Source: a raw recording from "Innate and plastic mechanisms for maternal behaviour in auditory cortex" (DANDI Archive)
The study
Mouse pups away from the nest emit ultrasonic distress calls, and virgin females can learn to retrieve them while co-housed with a mother and litter. The authors imaged calcium in excitatory or inhibitory neurons of female auditory cortex while playing tones, pup calls or calls morphed in tempo, to ask how much sensitivity to calls is innate and how experience and oxytocin shape it.

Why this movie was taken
It is one of many recordings in the collection, not chosen for what it shows, and may be uneventful. Mouse EV86 (C57BL/6) is a pup-experienced, co-housed virgin; right auditory cortex, in vivo two-photon imaging of excitatory neurons. One grey panel: a calcium indicator (not named), brighter as calcium rises with firing. Prototypical calls (most common interval between syllables) and non-prototypical calls were played; the session name suggests calls j1a (non-prototypical), j6b and j5b (prototypical), but sound times are not stored. Excerpt of raw frames 608-841 of 1220, about 0.256 s apart, 0 to 58.62 s. Five-frame running mean (1.3 s) blurs fast changes; spatially smoothed, fixed contrast, gamma 0.85. No correction for motion or bleaching; remaining flickering grain is photon noise. Scale not recorded; the picture may be rotated or mirrored.

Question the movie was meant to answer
Do excitatory neurons in the auditory cortex of an experienced virgin change in brightness during pup-call playback, which cells, and when?

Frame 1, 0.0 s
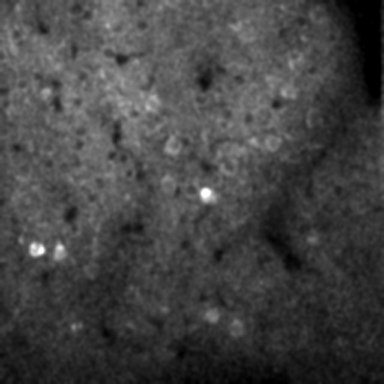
Excitatory neurons of the right auditory cortex, probably in the upper layers, sit here in a felt of their own dendrites and axons. Sound reaches them through the auditory thalamus and neighbouring cortical cells; when they spike, voltage-gated channels admit calcium, the indicator brightens, and pumps and buffers clear the calcium over a second or so. Local inhibitory neurons, not imaged here, normally keep such firing sparse and brief. In other work, co-housing makes a virgin's cortex respond to pup calls, and oxytocin helps by rebalancing excitation and inhibition; that was shown mainly in the left auditory cortex [PMC13321355], so this right cortex need not behave the same way.

At this moment most identifiable neurons look near rest: their somata are faint rings, because the indicator fills the cytoplasm and is largely kept out of the nucleus, and they barely rise above the neuropil. Three cells stand out, one nearly saturated and two neighbours; they may be firing, but a single frame cannot separate that from heavy expression or nuclear filling in an unhealthy cell, which would stay bright. Blood vessels, whose plasma carries no indicator, leave dark gaps, and the broad dark band is probably the shadow of a larger surface vessel. Small dark discs are probably unlabelled cell bodies or capillaries in cross-section.

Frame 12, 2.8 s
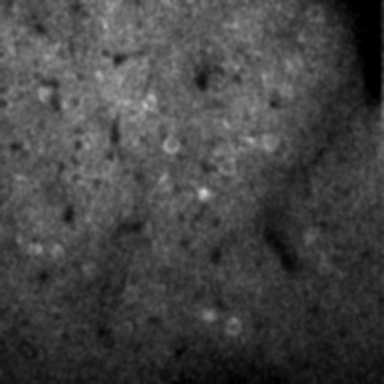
The three bright neurons are clearing calcium after a burst of firing that began before the excerpt. The neighbouring pair fades together, still bright at 0.5 s, much dimmer by 1.5 s and close to the surrounding neuropil by 2.8 s. This is what pumps and buffers would produce once spiking stops, with indicator kinetics and the averaging stretching the decline. The central neuron dims more gradually and remains the brightest, so it probably started with more calcium, kept firing longer or has a higher baseline.

This drop argues against permanent nuclear filling in the pair, and makes it less likely to be the whole explanation in the central cell. A slight tissue shift, probably including focus, sharpens some rings and alters small dark gaps late on, but the pair had mostly faded before then. Their parallel decay suggests shared input, possibly a call, though spontaneous activity fits equally well without sound times. Most other excitatory neurons show no clear transient, consistent with sparse firing.

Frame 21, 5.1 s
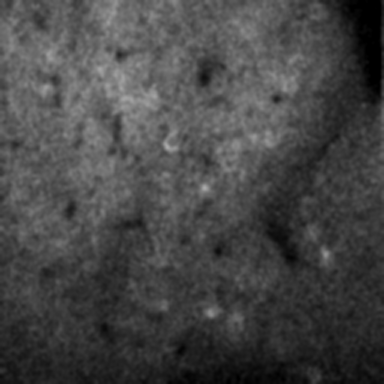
One excitatory neuron beside the elongated vessel probably begins firing around 4.1 s. Its soma, a faint ring at 2.8 s, becomes a compact bright spot and stays bright through 5.1 s. Spikes opening calcium channels would give this quick rise and sustained signal, but without sound times it cannot be tied to a call.

The cortex is also moving, probably with breathing or the animal's movement, so the imaging plane cuts different depths of the same cells. By 5.1 s the tissue has slid sideways and several ring-like somata have blurred, lost part of their outline or disappeared. This could also mimic the vessel-side cell's brightening by exposing its cytoplasmic cap. The central neuron shows a short process from about 3.1 s, probably a dendrite, then shrinks to a small, dimmer spot. The depth change falls mainly between 4 and 5 s, so only this last dimming is poor evidence of calcium clearance; its steady fade up to 2.8 s came while the rings around it kept their form. No coordinated population response is evident.

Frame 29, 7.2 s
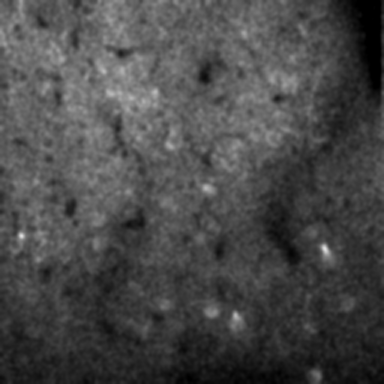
The imaging plane is still drifting through the cortex, so many of this interval's changes probably reflect different depths of tissue rather than new firing. Two thin processes, probably dendrites, emerge beside the broad vessel shadow at about 5.4 s, peak near 6.1-6.4 s and have largely gone by 7.2 s. Dendritic calcium could rise and fall this fast, but a fine capillary and small dark cell-sized profiles, which carry no indicator, come into view over the same seconds, favouring movement. The central neuron almost vanishes at 5.9 s and returns as a dim oval soma, a dip best read as focus.

The vessel-side neuron brightens further and elongates into what may be its soma and a dendrite's base. Continued spiking is plausible, but the changing section could contribute. A soma cut by the field's edge appears between 5.1 and 6.2 s and stays bright, and another, one of two neighbours nearer the centre, brightens from a dim ring over 6-7 s; either may be starting to fire. A distant spot, smaller than most somata, brightens steadily from about 6.4 s; it may be an active process or a cell's edge entering focus. The neuropil also brightens slightly across the field, so shared input or the drift could lie behind several of these changes.

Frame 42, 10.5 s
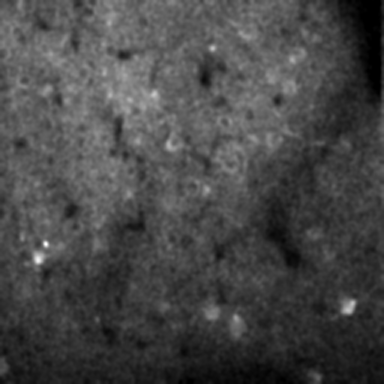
At least five excitatory neurons probably fire together, the clearest activity so far and close to a coordinated response. Between 7.2 and 8.4 s two neighbours light up, one as a ring around its dark nucleus with a short process, probably a dendrite, and the other as a filled soma. Over the same second the lower of two other somata doubles its signal, the soma cut by the field's edge brightens again, and a soma across the field makes a first, smaller rise. The neuropil between them brightens too, several per cent above its level at 4 s. In visual cortex such neuropil signals pool many axons and dendrites and are coherent over long distances [PMC5519560], so a shared drive such as a call, spontaneous network activity or arousal is plausible.

Vessels and tissue texture near the neighbours hold through their rise, so calcium entry explains it better than refocusing. The cells then clear separately: the ring and the lower soma within about 2 s, the filled cell far more slowly, perhaps from more spikes or a higher calcium load. The distant spot was part of the ring cell's process, already rising.

The vessel-side neuron fades over these seconds. The soma across the field rises again, more strongly, by 10.5 s, and a small spot, possibly a dendrite, flares beside the filled cell.

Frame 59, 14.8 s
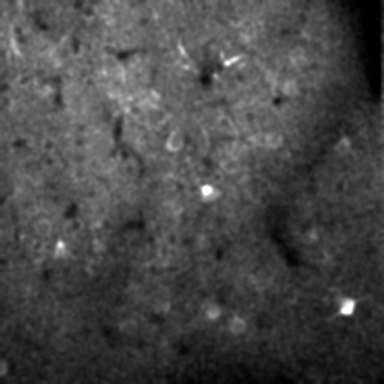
Several excitatory cells probably begin firing within about a second of each other at the end of this interval, a second bout of near-coordinated activity. A neuron near the centre of the field, only a weak spot at 14.1 s, is nearly saturated by 14.8 s, while a soma beside the earlier burst cells also lights up; by position it is one of the pair that was bright at 0 s, so it is firing again. Two thin processes, probably dendrites, flank the large dark vessel from 14.1 s and brighten further, suggesting calcium entering their branches. Vessels, neighbouring rings and tissue texture around the central cell stay as alike as usual across its rise, so rapid calcium entry explains it best. A call, spontaneous network activity or arousal could supply shared drive.

Before that, a compact spot at the edge of the large dark vessel flares alone, brightest near 12 s and gone by 14.8 s, and a soma beyond the broad vessel shadow brightens at 11.5-14 s; both look like separate, earlier bursts.

The earlier filled cell has cleared most of its calcium by about 12 s, with its neighbouring spot. The soma across the field instead climbs to saturation, showing fine processes by 14.8 s, which strengthens the case for sustained firing there.

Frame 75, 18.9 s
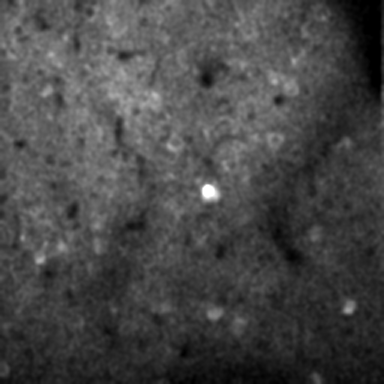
The cluster of activity that began near 14.8 s ends at different times in different cells, as expected if each neuron stops spiking and pumps out calcium separately. The soma near the earlier burst cells peaks around 15.6-16.1 s, tapering like a pyramidal cell, then sinks close to neuropil level by 18.9 s. The cell across the field dims from about 16.9 s, and its fine processes are lost. The processes flanking the large dark vessel are gone by 17.7 s, while another, probably a dendrite at the field's edge, peaks at 15.6-16.1 s and fades too, as does a soma cut by the field's corner. Main vessels stay nearly still, favouring calcium clearance, though a small depth change could remove thin processes.

The central neuron instead fills out by 15.6 s and stays saturated. Prolonged firing that keeps calcium high would do this; because the signal is at its ceiling, the plateau cannot show whether firing is steady or waxing and waning. Its filled look may mean indicator in the nucleus too, but that alone would not have switched it on. The filled cell of the 7-8 s burst brightens again from 17.7 s, beside the fading soma. Staggered timing fits loosely shared drive; no call can be assigned.

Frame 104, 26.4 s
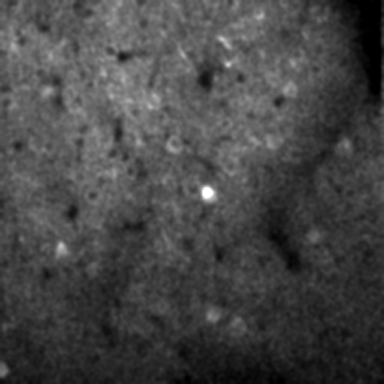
Several structures probably fire in overlapping bouts while their neighbours stay quiet. The tapering, pyramidal-looking soma that had nearly cleared by 18.9 s is bright again by 20.2 s, strongest at 20.5-22.5 s, and dim but visible at 26.4 s. Nearby vessels hold their shape, so a second round of spikes and calcium entry fits better than refocusing. The filled cell beside it, active in the 7-8 s burst, peaks around 20.0 s and has mostly cleared by 21.5 s; the soma cut by the lower edge of tissue in view, bright in that same early burst, peaks with it again, which hints at shared input to these two distant cells. A narrow process or cell edge at the far margin also lights up by 20.2 s, then fades from about 23 s.

The soma across the field has nearly cleared by about 22.5 s, while one cut by the field's corner peaks there and then dims by about two thirds by 26.4 s. Thin processes beside the large dark vessel reappear at 25.1 s. Their return suggests either recurrent dendritic activity or a recurring focal depth, since resting rings also change outline. The central neuron stays saturated, as prolonged firing would keep it. Loosely shared drive is possible, but no call can be assigned.

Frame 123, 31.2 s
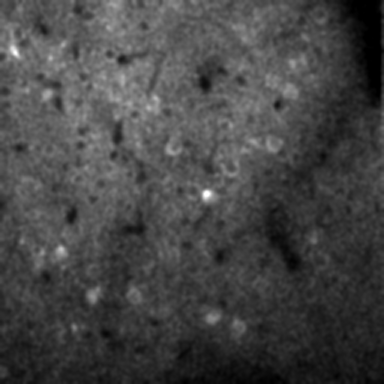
A pair of neighbouring excitatory neurons probably starts firing at the end of a quiet spell. Both are lost in the neuropil through 29.7 s. One then appears as a nearly filled soma and the other as a fainter ring around its nucleus by 30.5 s, and both are brighter at 31.2 s. They lie a few cell widths from the pyramidal-looking cell and are not the neurons that burst at 7.2-8.2 s, which sit on its other side; they were silent until now. The pyramidal-looking cell brightens slightly again and the old filled cell glows faintly, while a process at the field's edge, probably a dendrite, brightens from 29.7 s and peaks near 30.5 s, so a local shared input is possible.

A thin capillary and new resting rings emerge in these seconds, but the tissue around the pair keeps its usual likeness before and after, so calcium entry is the better reading.

The central neuron begins to dim after about 30.5 s, as if its long bout were ending. Earlier, the processes by the large dark vessel vanish by 27.1 s and the corner soma fades, leaving most cells quiet. No call can be assigned.

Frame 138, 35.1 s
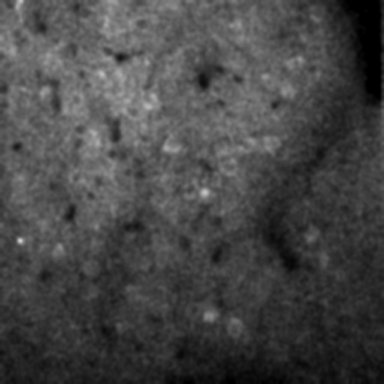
The excitatory neurons that were active near 31 s are probably returning to rest. The pair near the pyramidal-looking cell fades between 31.7 and 34.3 s and is nearly lost in the neuropil by 35.1 s. Its nearly filled member thins to a faint ring by 33.3 s, as expected when calcium is pumped out after spiking stops. The process at the field's edge clears faster, gone by about 33.3 s, as a thin, high-surface dendrite might. The pyramidal-looking cell also dims. The central neuron falls smoothly, losing about two thirds of its excess every 3 s, much as it did in the first seconds; this is slow calcium clearance after a long, heavy bout, or firing that tapers off.

The imaging plane moves late on: a thin capillary blurs, resting rings appear around 33.3-33.8 s and then blur, and the tissue slides between 34 and 35.1 s. Most of the central cell's and the pair's decline came before that slide.

A spot much smaller than a soma lights up between 34.3 and 35.1 s where the ring cell's process glowed at 7-8 s, so it may be that dendrite active again. A faint profile, probably a soma, brightens weakly beside a smaller elongated vessel from 34.3 s. No shared, call-like response is evident.

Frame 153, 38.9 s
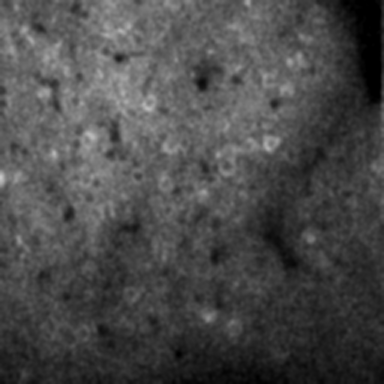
One excitatory neuron beside the broad vessel shadow probably fires a brief burst, among the cleaner single-cell transients so far. Its soma is a faint ring at 35.1 s, brightens by 36.3 s, peaks nearly filled at 36.9-37.4 s, then dims back to a ring by 38.9 s. That rise and fall fits spikes admitting calcium, which pumps then clear. Adjacent ring-like cells do not flare with it and the surrounding tissue keeps its texture, so refocusing alone is a weak explanation and the firing looks sparse.

The small spot that lit near 35 s stays bright to 36.9 s and is lost by 38.9 s, while a thin process, probably a dendrite, appears in a far corner at 37.6 s and then weakens.

From 38.4 to 38.9 s several things brighten together on the side of the field away from the shadow: a structure cut by the field's edge, a soma beside a small elongated vessel, a small spot near it, and the neuropil around them by several per cent. This looks like a local wave of calcium reaching cells and fibres at once, though resting rings also sharpen from 38.4 s as a small dark profile fades, so a depth shift may add to it. No call can be assigned.

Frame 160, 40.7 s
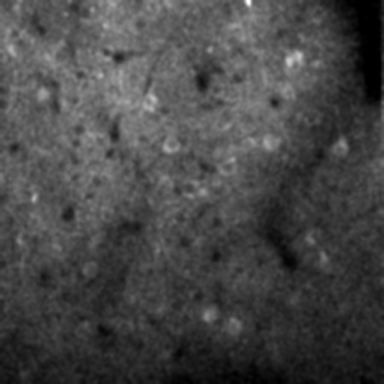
A local episode of activity ends and the imaging plane begins to shift. The soma beside the small elongated vessel, its neighbouring spot, the bright structure cut by the field's edge and the neuropil around them peak together at about 39.2 s and have faded by 40.2 s. Shared calcium clearing from cells and fibres would dim them together, but a thin capillary and several small dark profiles, probably vessels or unlabelled cells, come into view in the same step, so refocusing probably contributes and the two cannot be separated.

Two touching profiles near the dark margin of the field, perhaps adjacent somata or one cell's rim, were dim at 38.9 s and climb from 40.2 to 40.7 s. A structure at another edge climbs with them, as do a soma beyond the broad vessel shadow and a small spot, possibly a dendrite. The capillary is already visible and nearly steady by then, so rising calcium is the better explanation, although averaging can stretch a sudden shift. The cell that burst near 36.9 s dims further. Shared drive is possible; no call can be assigned.

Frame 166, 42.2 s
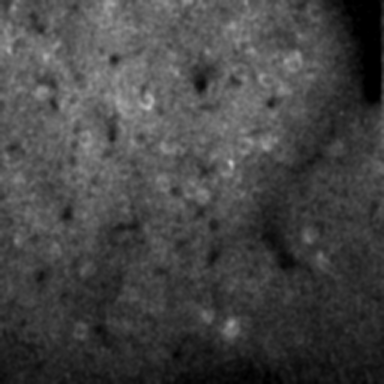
The cortex drifts to another depth again, so much of this interval's change is probably a new section through resting cells. Between 41.2 and 42.0 s the thin capillary segments blur out, vessels slide slightly, and several ring-shaped somata emerge near a vessel gap at resting brightness. The two touching profiles from the last note dim and open into one ring around a dark nucleus. They were therefore probably the cytoplasm of a single neuron; its ring stays outlined while it dims, so clearance after a short calcium rise and a change of section are both possible. The bright structure at the edge is lost by about 41.5 s, and the soma beyond the shadow fades, both readable as refocusing or calcium clearance.

The best candidate for firing is one of two neighbouring somata far from the rings, the same lower cell that joined the 7.2-8.4 s burst: it brightens by 41.2 s and stays bright while its neighbour dims, though a tilted shift in depth could do this too. A tiny spot on another soma's rim lights up only at 42.2 s, too late to judge. No shared call response is evident.

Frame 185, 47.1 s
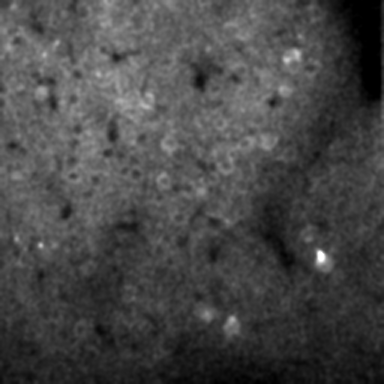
The vessel-side neuron that fired at 4-9 s fires again, now in a stronger, sustained burst with its calcium still high and climbing at the end. Its small, dim profile brightens by 44.5 s and is nearly saturated by 47.1 s, while the soma beside it stays a faint ring, so a common focus change explains this poorly. The lower of the two neighbouring somata, also active at 7-8 s, flares slightly earlier, between 43.3 and 44.5 s, and remains bright; these two cells were active within a few seconds of each other both times, possibly from shared input. The ring cell near the dark margin also brightens, more gradually, from about 44.3 s.

Earlier, two spots smaller than somata light up beside the large dark vessel at 43.0 s. They are probably dendrites or the tips of cells; one peaks near 43.5 s and fades by about 44.8 s, the other, where a spot flared at 12 s, peaks near 44.8 s and is nearly gone by 47.1 s. The tiny spot on the soma's rim peaks at 43.0-43.3 s and fades while its ring persists, suggesting a local calcium rise in a crossing process. Another spot flares near 46.3 s, where one did at 10.5 s.

Several resting rings sharpen by 47.1 s, so depth still shifts. The staggered onsets argue against one synchronous call response.

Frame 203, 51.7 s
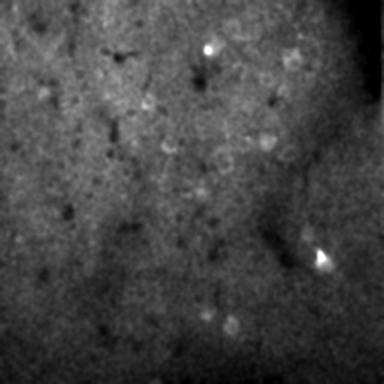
A neuron beside the large dark vessel probably fires a strong burst, starting after the vessel-side neuron has reached its plateau. Its compact spot is absent at 48.6 s, appears by 49.4 s, is nearly saturated by 50.2 s and remains bright at 51.7 s, with a dimmer rounded profile beside it. It lies where spots flared near 12 and 44 s, so it is probably the same cell or dendrite firing again. The adjacent vessel barely changes, so calcium entry is likelier than refocusing, although the spot could be a dendrite's base or another cell's cap.

A thin process in the far corner, probably a dendrite, lights up slightly earlier, at 48.6 s, peaks near 49.4 s and is gone by 50.9 s. Another small process, just beside the central neuron, flares around 49.4-50.4 s. The soma near the shadow that burst at 37 s then fills in from 50.2 to 50.9 s, a second, weaker calcium rise.

The vessel-side neuron peaks near 48.4 s, dips by 50 s and recovers by 51.7 s, suggesting repeated bouts of spikes rather than one steady discharge, while the lower soma of the neighbouring pair dims to a ring. Other resting rings come and go, so focus contributes. Loosely shared drive is possible; no call can be assigned.

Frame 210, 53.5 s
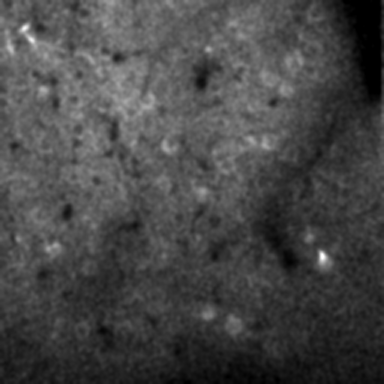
Thin processes in a far corner, probably dendrites, take up calcium again, while the imaging plane may be shifting slightly. Between 52.2 and 52.7 s a resting ring near the center breaks up and small dark vessel profiles appear beside the large vessel, signs of a somewhat new section.

The compact spot by that vessel fades from about 52.0 s to a weak remnant by 53.0-53.5 s, and its rounded companion is lost. Calcium clearance over a second or two would look like this, but refocusing could contribute, so the fade says little about when the burst ended. The soma near the shadow dims from filled to patchy with the same ambiguity.

In the corner, one thin process brightens by 52.7 s and a neighboring, angled one by 53.2 s, still climbing at 53.5 s. The same processes flared near 38 and 49.4 s, rising and falling together, as branches of one dendrite would if its neuron fired repeatedly. The pyramidal-looking soma of the 15-26 s bouts also reappears, patchy and moderate, from about 52 s; renewed firing is likely but the shift may help. The vessel-side neuron stays bright but shrinks. No call can be assigned.

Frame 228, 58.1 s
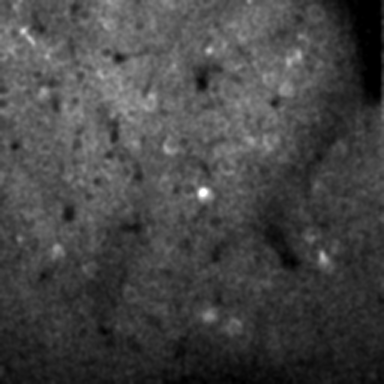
The central excitatory neuron probably fires a second long burst. Its soma, faint at 53.5 s, brightens by 54.3 s, is saturated by 55.0 s and has shrunk slightly by 58.1 s. Nearby vessels and a neighbouring ring-shaped soma change little during the rise, and it repeats the abrupt onset seen at 14.8 s, so calcium entry fits better than refocusing. Its filled look may mean some indicator in the nucleus, but that would not switch it on.

Other cells brighten with it. The pyramidal-looking soma of the 15-26 s bouts peaks near 55.3 s and again near 57.3 s, a soma beyond the broad vessel shadow peaks near 55 s, and the neuropil is several per cent brighter at about 54.4 s than at 52 or 57.5 s. This is another moment of loosely shared activity. The small spot beside the large vessel, left as a remnant before, brightens again, peaks near 56.3 s and then fades, a further calcium rise. The vessel-side neuron dims gradually, as if its long burst is ending.

The corner dendrites peak near 54.0 s, are mostly gone by 55.0 s and one returns by 57.3-58.1 s; dark profiles sharpen as it does, so the return may be partly focus. Most cells stay quiet; no call can be assigned.

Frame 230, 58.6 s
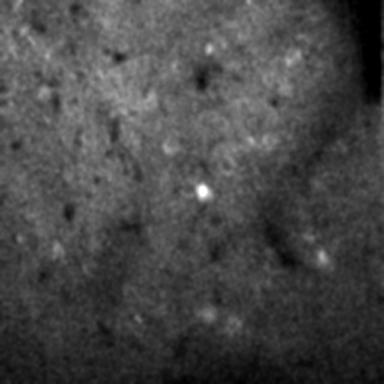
The cortex slips to another depth as the excerpt ends, and few neurons clearly change their firing. The fine dark capillary segments and small unlabelled profiles soften together from 58.1 to 58.6 s, while the corner dendrite fades and a nearby resting ring blurs. Their joint change points to refocusing, so this last fade of the dendrite says little about its calcium.

The central neuron's bright profile broadens again in the same step. Its slight shrinkage by 58.1 s was therefore probably at least partly focus; its calcium probably remains high. The vessel-side neuron has dimmed well below its peak and now holds nearly steady. A tiny process that appears only at 58.6 s is too late to judge.

Across the excerpt, a minority of excitatory neurons probably fire in bouts, some recurring in the same cells. Most onsets are staggered, but several cells and the neuropil brighten together near 8 s, and a few near 15 s and 55 s. Without sound times, none can be called a response to pup calls.

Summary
Excitatory neurons of this right auditory cortex integrate thalamic and local cortical input. Spikes let in calcium, which brightens the indicator until pumps and buffers clear it, while inhibition normally keeps firing sparse. Here most somata stayed faint rings, and a minority probably fired in bouts lasting about one to fifteen seconds, several more than once. A neighbouring pair cleared calcium from 0 to 2.8 s. At 7.2-8.4 s at least five separate somata and the surrounding neuropil brightened together, the nearest thing to coordinated activity; several cells and dendrites followed within about a second near 15 s. A tapering, pyramidal-looking soma, one of the first pair, fired again at 15-16, 20-26 and 53-58 s. A cell beside the vessel shadow burst briefly near 37 s. The vessel-side neuron was active at 4-9 s and again from 44.5 s, peaking near 48 s and dimming by 58 s. The central neuron was bright at 0 s, from 14.5 to about 31 s, and from 54.5 s onward. Depth shifts, clearest at 4-5 and 41-42.5 s, left thin processes and some faint changes ambiguous.

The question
The movie answers it partly. Some excitatory neurons very probably change their calcium, but nothing shows that calls caused it. The best candidates are the fading pair (0-2.8 s), the five co-active somata (7.2-8.4 s), the central neuron (rises at 14.1-15.0 and 53.9-55.0 s), the brief burst by the vessel shadow (36.3-38.9 s) and the vessel-side neuron (from 44.5 s); tissue around them kept its usual appearance while they changed. A population-wide response is not established, but the neuropil brightened by several per cent across much of the field near 8 and 54.5 s, and mainly on one side at 39 s, with some cells joining. A call, spontaneous network activity, arousal or movement could drive these, and the 8 s event closely follows the largest tissue shift. Sound times, motion correction and repeated presentations would be needed to separate call responses from spontaneous firing, and prototypical from non-prototypical calls.

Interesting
1. A small cluster of neighbours takes turns. The tapering cell (0, 15-16, 20-26, 53-58 s), a filled cell (7.5-12, 18-21 s) and a ring cell (7.5-9.5 s) sit side by side, yet often fire at different times. In other mouse auditory cortex, groups of spontaneously co-active cells are more compact than chance [PMC6968873]; here adjacency does not guarantee joint firing. Confidence is moderate, since identity rests on position. Register the recording and compare pairwise correlations with distance, against shuffled data; paired recordings would test connection.

2. The central neuron switches on within a second, stays saturated for up to about fifteen seconds and then fades over several seconds while tissue around it looks unchanged. This favours prolonged bursting over focus; its filled look may still mean indicator in the nucleus, a sign of a stressed cell. Confidence is moderate for calcium, low for cause. A recording below saturation with a structural marker, or targeted electrical recording, would decide.

3. Neuropil and several somata rose together near 8 s. This suggests a shared input whose fibres and dendrites are seen along with the few cells it drives to spike. Confidence is moderate for shared calcium, low for cause, as the tissue had just moved. Record pupil size, movement and sound times together, including silent trials.

